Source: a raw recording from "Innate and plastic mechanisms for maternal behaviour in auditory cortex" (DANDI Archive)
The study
Pups away from the nest emit ultrasonic distress calls, and virgin female mice can come to retrieve them while co-housed with a mother and litter. The authors image calcium in excitatory or inhibitory neurons of female auditory cortex during pure tones, pup calls and tempo-morphed calls, asking how much call sensitivity is innate and how experience and oxytocin shape it.

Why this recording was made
It is one of many, across animals, cell types and sounds, and was not chosen for what it shows. EV40 is a pup-experienced (co-housed) virgin, C57BL/6. This is in vivo two-photon imaging of inhibitory neurons in left auditory cortex; a cell brightens as calcium rises with firing. The indicator is not named. Pup calls were played, but sound times are not stored. The session name lists calls j1a, j8a and j3a; the notes class j1a and j3a as non-prototypes and do not class j8a. One grey panel; scale not recorded. The clip runs 0 to 58.11 s (228 frames, about 0.26 s apart), from raw frames 329-562 of 1220. A 7-frame running mean (1.8 s) and 1.3 px smoothing blur fast events; fine flickering grain is photon noise. Contrast is fixed; motion and bleaching are uncorrected, and the view may be rotated or mirrored.

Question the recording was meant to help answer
Do inhibitory neurons in an experienced female's auditory cortex change activity while pup calls are played, and which ones?

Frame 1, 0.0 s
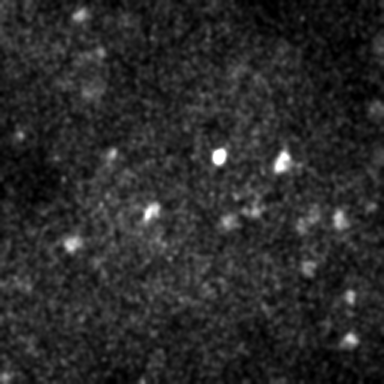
Inhibitory interneurons, the GABA-releasing minority of cortical cells, are what we are watching in the left auditory cortex of a virgin female who has lived with a mother and litter. In cortex generally, sound-driven thalamic and local excitatory input recruits these cells, and their GABA limits how strongly and for how long excitatory neighbours fire; in other work, pup experience and oxytocin shift this balance so that calls are encoded more reliably. When an interneuron fires, calcium enters through voltage-gated channels and its indicator brightens, decaying more slowly than the spikes. The experiment asks which of these cells change activity around pup calls.

At the start, roughly fifteen somata stand out, scattered as expected for a sparse class, over a faint haze that is probably indicator in fine dendrites and axons. Their resting signals differ widely: one compact, round cell is at the display ceiling, so further rises in it would be hidden, and its tapered neighbour is nearly as bright, while several below them are dim. One dim soma looks like a partial ring, consistent with indicator excluded from the nucleus. A single frame cannot separate ongoing firing from indicator level or focal depth, so this is the baseline, with no response yet attributable to sound.

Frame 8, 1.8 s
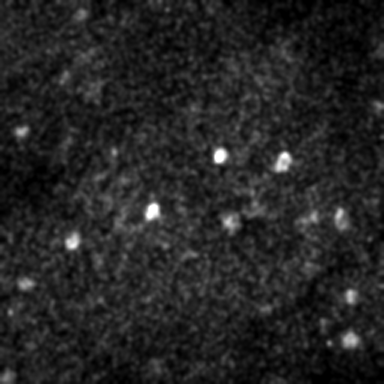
The tissue probably shifted slightly relative to the imaging plane here, so most of what changes is which slice of each interneuron we see, not clearly how much it fires. Cells change in opposite directions at about the same time, mostly between 0.5 and 1.0 s. The soma left of and below the brightest cell goes from slanted to compact and brighter, and two interneurons near the left edge become clearer. Meanwhile the small cell above it thins to a faint streak, and a soma at lower right fades. Shape and position change along with brightness, and the left-hand cells move more than the right-hand ones, which fits a tilting or moving brain better than a shared sound-driven calcium rise.

The tapered neighbour now shows a darker centre, as expected if the optical section crosses a nucleus that excludes indicator. Real firing in the brightened cells cannot be ruled out; a rise and decay at fixed shape would be stronger evidence of it.

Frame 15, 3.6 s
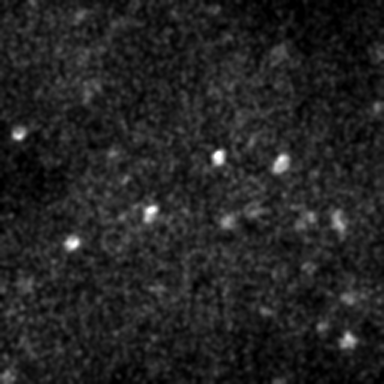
The interneurons show no clear shared calcium response here; the tissue is still shifting through the imaging plane. From about 2.8 s the somata slide together, by roughly a sixth of a cell body at 3.6 s, while their signals change in opposite directions. The interneuron near the upper left edge becomes rounder and brighter, mostly after 3.1 s, whereas the cell near the lower left edge, the upper of the lower-right pair and the dim central cell fade. The cell left of and below the brightest one also loses some signal and its compact outline. The bright soma between it and the lower-left edge holds its signal.

The tapered neighbour gives a separate clue: its dark centre closes progressively between 2.0 and 3.1 s without the cell brightening overall. That fits a section sliding off an indicator-poor nucleus into cytoplasm, supporting the earlier reading. The left-edge cell could still have fired, but its shape changed too. The fading cells could be decaying calcium or sinking out of focus; averaging over 1.8 s also makes an abrupt shift look gradual.

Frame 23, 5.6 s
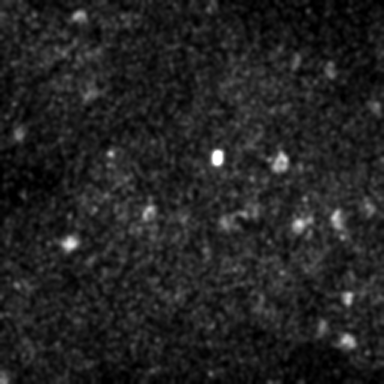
The tissue finishes its sideways slide by about 4.4 s, leaving different slices of the interneurons in view, with no common calcium response. The tapered neighbour's dark centre reopens from about 4.4 s, and the cell left of and below the brightest one dims into a partial ring, as expected if the section re-enters their nuclei. The left-edge cell peaks near 4.4 s and fades, mostly after 4.9 s, while faint somata emerge at upper right and the top-left one becomes compact. This is not a simple return to an earlier view, when the left-edge cell was becoming clearer.

Two interneurons remain candidates for real firing. In the dim pair well right of centre, beside a crescent-shaped cell, the lower-left member brightens into a compact soma between about 4.1 and 5.4 s while its partner does not. The brightest cell fills out at the display ceiling by 4.6 s, hiding any further rise. Both could also simply be better centred in the plane, and without sound times neither can be tied to a call.

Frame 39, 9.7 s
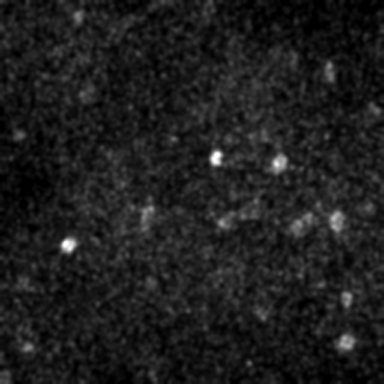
The interneurons again show no shared calcium response, but one of the two earlier candidates has now risen and fallen. In the pair beside the crescent-shaped cell, the lower-left member loses much of its signal by 6.4 s and is a dim ring by 6.9 s, regains a little around 8.2 to 8.7 s, then fades again, while its partner changes little. A brief firing bout followed by calcium clearance could produce this. The somata stay almost fixed sideways throughout, and the tapered neighbour's nearly steady ring over the first second argues against a large shift there. However, the left-edge cell and the small soma beside the lower-right cell fade at about the same time, so the section may simply have entered the candidate's nucleus.

Later changes look more like slow movement through depth. The tapered neighbour's dark centre fills around 8.4 to 9.0 s, and the crescent-shaped cell rounds out by 9.7 s. The brightest cell becomes smaller and notched by then, so its earlier filling-out was probably at least partly better centring. The lower-left interneuron stays bright throughout, consistent with sustained firing or simply high indicator.

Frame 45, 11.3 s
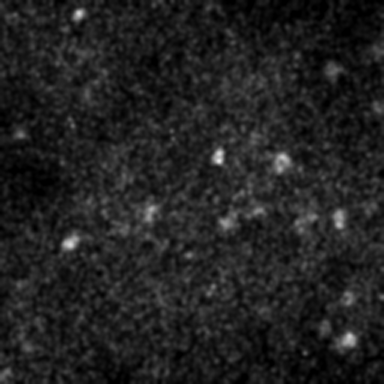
The tissue slips again through the imaging plane, and no calcium rise is shared across the interneurons. From about 10.2 s the somata slide together, back toward the position they held in the first 3 s, while changing shape: the tapered neighbour opens into a ring around its probable nucleus by about 10.5 to 11.3 s, the crescent-shaped cell narrows, and the small soma beside the lower-right cell re-emerges from about 10.0 s. Small spots also appear below the centre, perhaps processes or the edges of other cells.

The top-left interneuron brightens steadily into a compact soma, mostly from 10.5 s, making it a firing candidate, though it also became compact during the 5.6 s shift, so better centring is just as plausible. The brightest cell falls largely below the display ceiling, and the lower-left cell dims as it elongates. Calcium clearance could contribute to both losses, but the altered outlines favour a different slice, so the lower-left cell's earlier steadiness is weak evidence for sustained firing.

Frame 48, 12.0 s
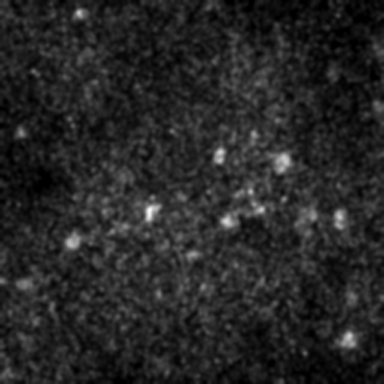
The interneuron left of and below the brightest cell brightens sharply, but probably in large part because the tissue is carrying it back into the plane. By 12.0 s all the somata have slid together by about a quarter of a cell body, back toward the position of the first 3 s, when this same cell was bright and compact. Its cytoplasm takes on a hooked outline by 11.5 s, then brightens to 12.0 s, as an indicator-rich rim, or a soma with a proximal dendrite, would on moving into better focus. Calcium entering during a bout of spikes could add to this. In the central pair, below the brightest cell, the lower-left member also brightens, mostly in the last step, while thin branched structures, possibly dendrites, sharpen beside its partner.

Other cells argue against a shared response. The upper-right soma and the small one beside the lower-right cell fade, the lower-left cell dims and rounds up, and the tapered neighbour's dark centre partly fills. The top-left interneuron loses its recent gain, which fits either calcium clearance or defocus. A faint soma emerging at the lower left edge points again to a depth change.

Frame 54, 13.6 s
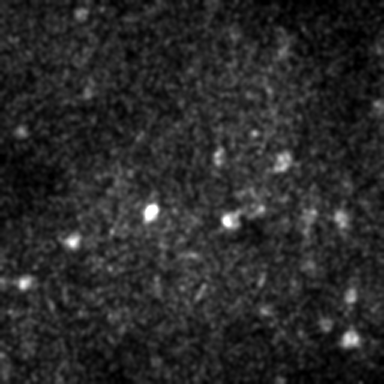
The lower interneurons gain signal together, probably as tilt brings them into the plane, although some firing may add to it. The cell left of and below the initially brightest one is at the display ceiling from about 12.3 s, and its hooked outline fills into a solid oval. In the central pair, the lower-left member rises too, mostly from 12.5 to 13.3 s, while its partner changes little. The cell near the lower-left edge becomes compact and brighter, the lower-right cell brightens, two small somata emerge beside it, and short processes, probably dendrites or axons, sharpen.

The sideways slide has nearly stopped by about 12.3 s, yet these signals keep climbing, so either the depth is still changing or spike-driven calcium entry contributes; overlapping rises could reflect common excitatory input. Two cells go the other way. The top-left interneuron dims, and so does the initially brightest cell, although it was at the ceiling when the somata sat in much the same sideways position during the first 3 s. Its loss could therefore be reduced firing, unless the depth differs from then. The tapered neighbour's uneven centre suggests that it may.

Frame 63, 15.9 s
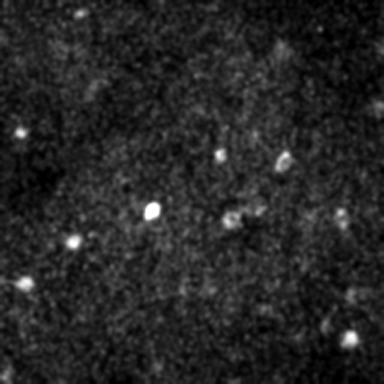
Several lower interneurons reach their highest signal while the tissue hardly moves sideways, so the changes come from depth, firing or both. The oval cell stays at the display ceiling and becomes broader and rounder. The cell near the lower-left edge, dim until 12 s, sits at the ceiling from about 14.1 to 15.6 s, and the lower-right cell climbs to it by 15.9 s. Common excitatory input could raise these cells together; a tilt that favours the lower part of the field would do the same.

Other changes point to depth. In the central pair, the lower-left member turns from a filled soma into a clear ring by about 14.8 to 15.1 s, and the tapered neighbour opens into a ring too, consistent with the section entering both nuclei. The short processes below centre and the small somata beside the lower-right cell fade. Yet the pair member's rim keeps dimming to 15.9 s after its ring has formed, so calcium clearance after firing may add to the loss. The left-edge cell brightens mainly from 14.8 s, and the initially brightest cell sharpens only near the end. These staggered changes argue against a single shared response.

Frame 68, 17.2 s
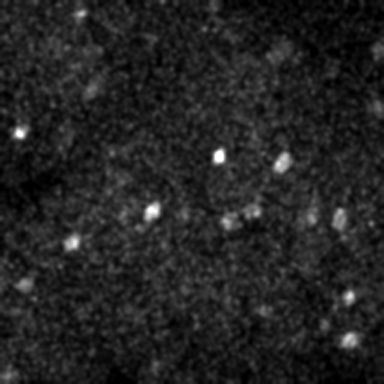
The long-saturated oval interneuron now loses signal, but the tissue starts sliding back at the same moment, so the loss is not a clean sign of calcium clearance. The somata begin to move together from about 16.4 s, and from then the oval cell's bright profile shrinks; by 17.2 s much of the soma is below the display ceiling and notched at one side. A pure calcium fall should dim a cell without reshaping it.

Its neighbours favour movement as the main cause. The two cells farther toward the lower left dim too, the edge one first and most strongly, and the lower-right cell fades. The left-edge cell climbs to the ceiling, as it brightened when the tissue slid back from this position at 3.1 to 4.4 s. The initially brightest cell returns to the ceiling, the soma above the lower-right cell becomes compact and more than doubles its signal, and the upper-right partner in the central pair emerges. The dark centres of the tapered neighbour and crescent-shaped cell also fill, as expected if the section leaves their nuclei. Added firing in the initially brightest cell or the small soma remains possible, but no shared call response is evident.

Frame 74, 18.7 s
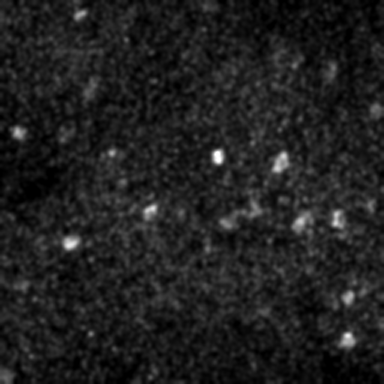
The tissue keeps sliding back through the imaging plane, and again no calcium rise is shared across the interneurons. The soma beside the crescent-shaped cell, the lower-left member of that pair, re-emerges from about 17.4 s, first as a patchy outline, then with a brighter lower-left side by 18.4 to 18.7 s. It rose in the same way at 4.1 to 5.4 s, just as the tissue had come back from the same displaced position. That repeat favours a slice coming into focus over firing in both cases, although firing could add to the late gain. Faint somata also appear left of the initially brightest cell and at upper right, while the upper-right member of the central pair changes from a ring to a branched profile, perhaps a cell edge with dendrites.

The oval interneuron keeps dimming but narrows to a slanted, notched shape, so its loss still cannot be read as clean calcium clearance. The left-edge cell fades mainly after 17.7 s, whereas the soma just below and left of the oval cell stays bright. That mismatch between neighbours argues against simple bleaching, but different firing and different depth remain inseparable.

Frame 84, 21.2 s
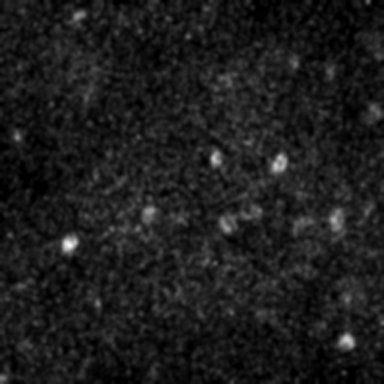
The imaged plane probably continues through the interneurons, crossing the middle of some somata as it leaves others. The lower-left member of the close pair changes from a patch to a ring between about 20.0 and 21.2 s, its partner becomes a fainter ring, and the tapered neighbour keeps its dark centre, so the section likely crosses all three nuclei. The soma to the right of the pair fades steadily after about 19.5 s, its brighter side included. Clearance after a firing bout would fit, but the small soma above the lower-right cell and the left-edge cell fade too, favouring depth.

The initially brightest cell falls below the display ceiling and narrows, so reduced firing cannot be separated from defocus. The bright soma at lower left stays strong and rounds up, while a thin, beaded process, probably a dendrite or axon, emerges from about 20.5 s between it and the dim oval interneuron. No shared calcium rise appears.

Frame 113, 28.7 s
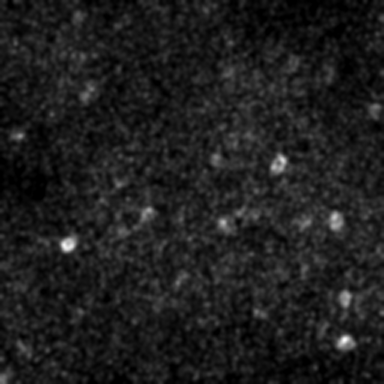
The plane probably slips out of some interneuron nuclei and back again, while the initially brightest cell becomes a better candidate for reduced firing. The tapered neighbour shows the excursion: its dark centre fills by 23.8 s, a short point that is probably a proximal dendrite appears on its upper side at 25.1 to 26.1 s, and the ring returns by 27.4 s. The close pair's lower-left member flattens to a streak and then becomes a patch, also consistent with a changing slice.

The initially brightest cell stays compact to 26.1 s, then fades to a faint soma by 28.7 s. Calcium clearance after firing stops could do this, and its neighbour's return to a ring like that at 21.2 s makes a large local shift less likely. Tilt remains possible, because the top-left cell also fades while the small soma above the lower-right cell sharpens. The bright lower-left soma stays strong throughout, so no shared response or general bleaching is evident.

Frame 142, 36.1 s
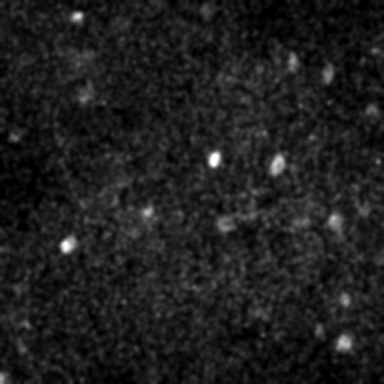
The upper interneurons brighten as a group, and because the tissue hardly moves sideways, either shared drive or a change of depth must explain it. The initially brightest cell stays faint until about 31.2 s, then brightens steeply to 33.5 s, dips slightly and is back at the display ceiling by 36.1 s. The nearer of the two upper-right somata rises with it, mostly between 32.3 and 33.8 s, while the outer one gains modestly and the top-left cell climbs slowly from about 30 s to 36 s. Common excitatory input could drive such a group, but without sound times a call response cannot be claimed.

Other cells keep movement in play. The tapered neighbour's ring closes as these cells rise, as expected if the section leaves its nucleus, while the crescent-shaped cell and the soma above the lower-right cell dim. The small soma beside the lower-right cell appears, peaks near 31.2 s and fades by 33.3 s, just before the upper group brightens. The top-left and initially brightest cells also faded together before 28.7 s, so the earlier case for reduced firing needs the same caution. The bright lower-left soma stays strong, so gains are not field-wide.

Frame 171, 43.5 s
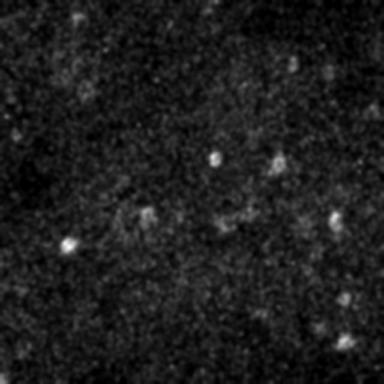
One small interneuron gives the cleanest firing-like signal so far, while the upper cells fade and partly return. The small soma above the lower-right cell begins to brighten at about 40.4 s, more than triples its signal by 42.0 s and is nearly back by 44 s. It stays compact in the same place through both rise and fall, the somata hardly move sideways, and the lower-right cell shows no such pulse. A short spike burst followed by calcium clearance would do this, with averaging slowing both edges.

Depth movement is still a rival. The tapered neighbour's ring at 37.4 s fills by 41.0 s, a thin upper process, probably its proximal dendrite, shows at 42.2 s, and the ring then returns. The crescent-shaped cell extends a tail and then becomes compact and brighter.

The initially brightest cell falls from the display ceiling to faint by 39.9 s and regains some signal by 43.5 s. The top-left and nearer upper-right somata fade to about 41 to 42 s and then partly recover. These upper cells have now dimmed, risen and dimmed more or less together, as repeated tilt or shared input could produce. The lower-left soma instead peaks near 37.1 s.

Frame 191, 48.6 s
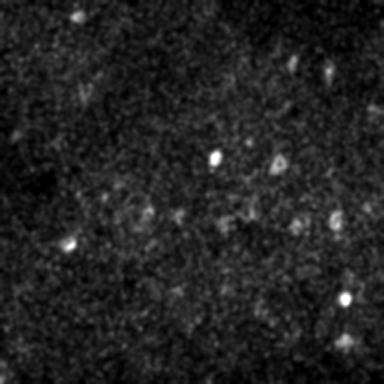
The small interneuron above the lower-right cell brightens strongly again, but this time the tissue starts to slide as it rises. It stays dim to about 47.4 s, brightens from 47.6 s and reaches the display ceiling by 48.6 s as a compact soma. A spike burst driving calcium entry would do this, and in another recording of this same field the cell pulses in the same way while its surroundings are almost still, so firing is plausible. But all the somata move together from about 47.4 s, by roughly an eighth of a cell body at 48.6 s, so recentring may add to the gain.

Other cells rise with the slide: the initially brightest interneuron returns to the ceiling, the top-left and outer upper-right somata brighten, and the soma beside the crescent-shaped cell re-emerges, as it did during earlier slides. Shared excitatory input is possible, though not tied to a call. At 36.1 s the upper cells rose as the tapered neighbour's ring closed; now they rise as it reopens, so one repeated tilt does not explain everything.

The tapered neighbour filled by 45.3 s before its ring returned, and the crescent-shaped cell opens around a dark centre. The lower-right and lower-left cells show no matching rise, so any activation is selective.

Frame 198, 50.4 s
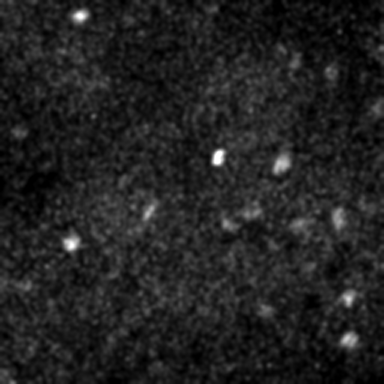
The small interneuron above the lower-right cell now loses its signal, but tissue movement spoils the decay as a test of firing. It holds at the display ceiling as a compact soma to about 49.7 s, then dims to 50.4 s while shrinking to a wedge with a short lower point. Calcium clearance after a spike burst would dim it over this sort of time, but the new outline suggests that the section is also leaving its centre.

The somata slide together by about a quarter of a cell body over these 2 s, and the neighbours change slice: the tapered cell's dark centre fills from 49.7 s, the crescent-shaped cell's centre closes, and the lower-right cell becomes rounder. The soma beside the crescent-shaped cell peaks near 49.7 s and fades, again while the tissue passes through this range of positions, so its signal looks mainly positional. The upper interneurons now diverge. The initially brightest cell stays at the ceiling and the top-left one brightens strongly, while the two upper-right somata fade. That split weakens the shared excitatory input suggested at 48.6 s, though separate firing in individual cells remains possible.

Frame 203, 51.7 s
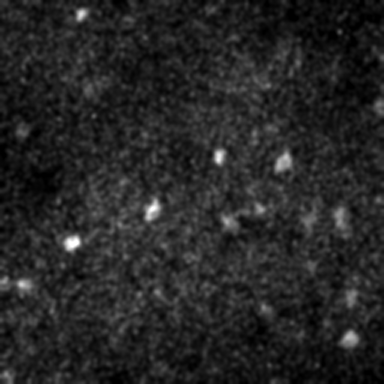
The tissue slides on and probably tilts, trading the upper interneurons for those at lower left, with no shared calcium rise. The oval interneuron widens from a thin slanted streak and brightens steadily, most clearly from 51.2 s. The lower-left soma is at the display ceiling, and the cell near the lower-left edge becomes compact. Meanwhile, the initially brightest interneuron narrows and falls largely below the ceiling, the top-left one dims, and the two upper-right somata nearly vanish.

The somata have now returned, to within a small fraction of a cell body, to the sideways position they held in the first 3 s and from about 12 to 16.5 s. The oval and lower-left-edge cells were bright and the upper-right somata faint each time, so position probably dominates these signals. Interneurons can inhibit one another, so opposed activity is possible, but these cells also change outline. The tapered neighbour stays filled and grows an upper point, probably its proximal dendrite.

The small soma above the lower-right cell keeps fading into a thin profile, so calcium clearance remains inseparable from loss of focus.

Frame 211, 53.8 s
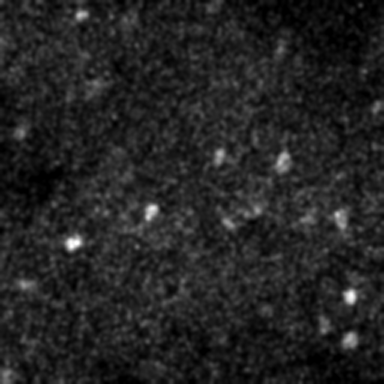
The small interneuron above the lower-right cell brightens again, reversing its fade, and this time the tissue is nearly still as it does so. Its thin profile brightens most steeply from 52.0 to 52.7 s and then holds as a compact, bright soma to 53.8 s, while the lower-right cell barely changes. The somata stay in the same sideways position from 51.7 to about 53.3 s, so a renewed spike burst with calcium entry is more likely here than at 48.6 s. The tapered neighbour is filled and pointed both before and during the rise, so the signal is not simply tied to that cell's slice, though local tilt could still recentre the soma.

The tissue starts back after about 53.3 s. Around then another small soma emerges beside the lower-right cell, the tapered neighbour becomes uneven, and the central pair's lower-left member thins to a streak. The oval interneuron rounds up to about 53.0 s, then dims and notches. The initially brightest cell fades steadily until about 53.2 s, by clearance or defocus, as the small soma rises; at 48.6 s they rose together, so a consistently shared drive looks less likely.

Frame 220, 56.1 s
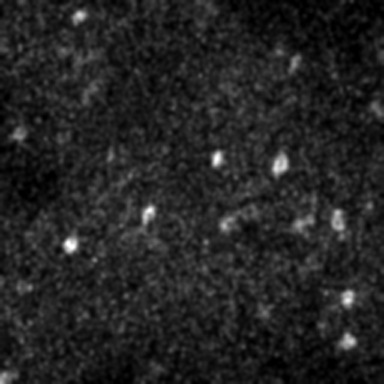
The tissue slides back into another slice of several interneurons, and the initially brightest cell recovers along with it. The tapered neighbour opens from an uneven soma into a clear ring by 55.8 s, and the crescent-shaped cell develops a dark centre from about 55.3 s, as expected if the section enters both nuclei. Beside it, the soma right of the central pair brightens and extends a thin, bent process, probably a dendrite coming into focus; this cell has come into view during each earlier slide back. The oval interneuron narrows and gains a short lower tail.

The initially brightest interneuron climbs gradually from its low near 53.2 s, faster after about 55.3 s, and touches the display ceiling at 56.1 s. Spike-driven calcium entry could do this, but it also becomes more compact as the tissue slides and its neighbour's ring forms, so better centring is equally plausible.

The small soma above the lower-right cell stays bright to about 55.3 s, then dims modestly and looks divided. Calcium clearance may contribute, but its changed outline again spoils the decay test, and no shared response appears.

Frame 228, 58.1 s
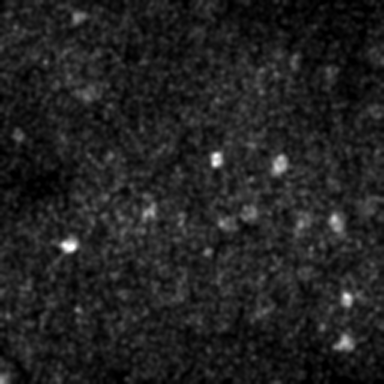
The tissue completes its slide back through the imaging plane, and the clip ends without a shared calcium response. The central pair diverges: the upper-right member resolves into a faint ring by about 57.9 s, while its lower-left partner dims from a compact patch to a weak ring, as expected if the section enters both nuclei. The tapered neighbour's ring closes, and a small spot sharpens below the pair from 57.1 s, probably a process crossing the plane. The lower-left soma stays at the ceiling and shows a thin process, probably a dendrite.

The oval and top-left interneurons fade steadily; calcium clearance may contribute, but the oval cell breaks into a patchy profile as the tissue leaves the position where it is bright. The initially brightest cell holds near the ceiling to about 57.3 s and then looks slightly divided, although its neighbour's ring closes, so its late rise is not tied simply to that slice, and sustained firing remains possible. Across the clip the small soma above the lower-right cell is the best firing candidate, but motion and missing sound times leave no cell attributable to calls.

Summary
Inhibitory interneurons restrain and time the firing of excitatory neighbours by releasing GABA. In auditory cortex generally, sound-driven excitation recruits them, and calcium entering with their spikes brightens the indicator. Here a sparse set of somata kept its layout for 58 s while individual signals rose and fell at different times.

Tissue movement shaped much of this. The somata slid together, by up to about half a cell body, and sat in one displaced position three times: in the first 3.6 s, from about 11.5 to 17.7 s and from 50.7 to 55.3 s. Each time the oval cell and the cell near the lower-left edge were bright and the upper-right somata faint, and the haze between cells was mostly stronger, so these signals mainly follow position. The soma beside the crescent-shaped cell came into view as the tissue slid out of or toward that position, near 5, 19, 50 and 56 s.

Two cells depart from that pattern. The small soma above the lower-right cell pulsed from 40.4 to 44 s and rose again at 52.0 to 52.7 s while the tissue was nearly still sideways; it also brightened during slides, near 17.7 and 49 s. The initially brightest cell was at the display ceiling in the first displaced period but dim in the next two, and it faded by 28.7 s and returned by 33.5 s with little sideways movement. No rise was shared by all cells.

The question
This movie answers only a small part of it. Some interneurons probably changed their firing, but it does not show that pup calls caused this, because sound times are missing. The best candidate is the small soma above the lower-right cell: its 40.4 to 44 s pulse rose and fell at nearly fixed shape while the lower-right cell showed no such pulse. In another recording of the same field in this mouse, with tempo-morphed calls and much less movement, the same soma pulses repeatedly, once while the tissue is almost motionless. The initially brightest cell (28.7 to 36.1 s) is a weaker candidate, because other upper cells changed with it, and the oval cell is weaker still. Without a non-call comparison, call selectivity cannot be judged, nor can an effect of experience without a naive animal.

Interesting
1. The small soma above the lower-right cell pulses for a few seconds while its neighbour does not. It may fire in bursts on private input, or local tilt may recentre it. Confidence in bursting is moderate; a link to calls is untested. Aligning its pulses to sound times, with a calcium-independent reference or cell-attached recording, would test both.

2. The initially brightest, top-left and upper-right interneurons fell and rose roughly together between 28.7 and 43.5 s with little sideways motion, and the haze tended to brighten in the displaced periods. Arousal or body movement could drive cells and tilt the brain at once; in other mice, running and arousal push individual auditory cortical neurons up or down (PMC10216262), and depth shifts of several micrometres occur in awake imaging (PMC7318612). Confidence in shared drive is low. Tracking pupil, running and depth would separate these.

3. The lower-left soma stayed conspicuous throughout, while the tapered neighbour repeatedly showed a dark centre. High tonic firing, more indicator or a different interneuron subtype could explain the contrast; some indicators fill nuclei after long expression (PMC9699699). It was seen clearly, but its cause is very uncertain. A nuclear marker, subtype staining and cell-attached recording would help.

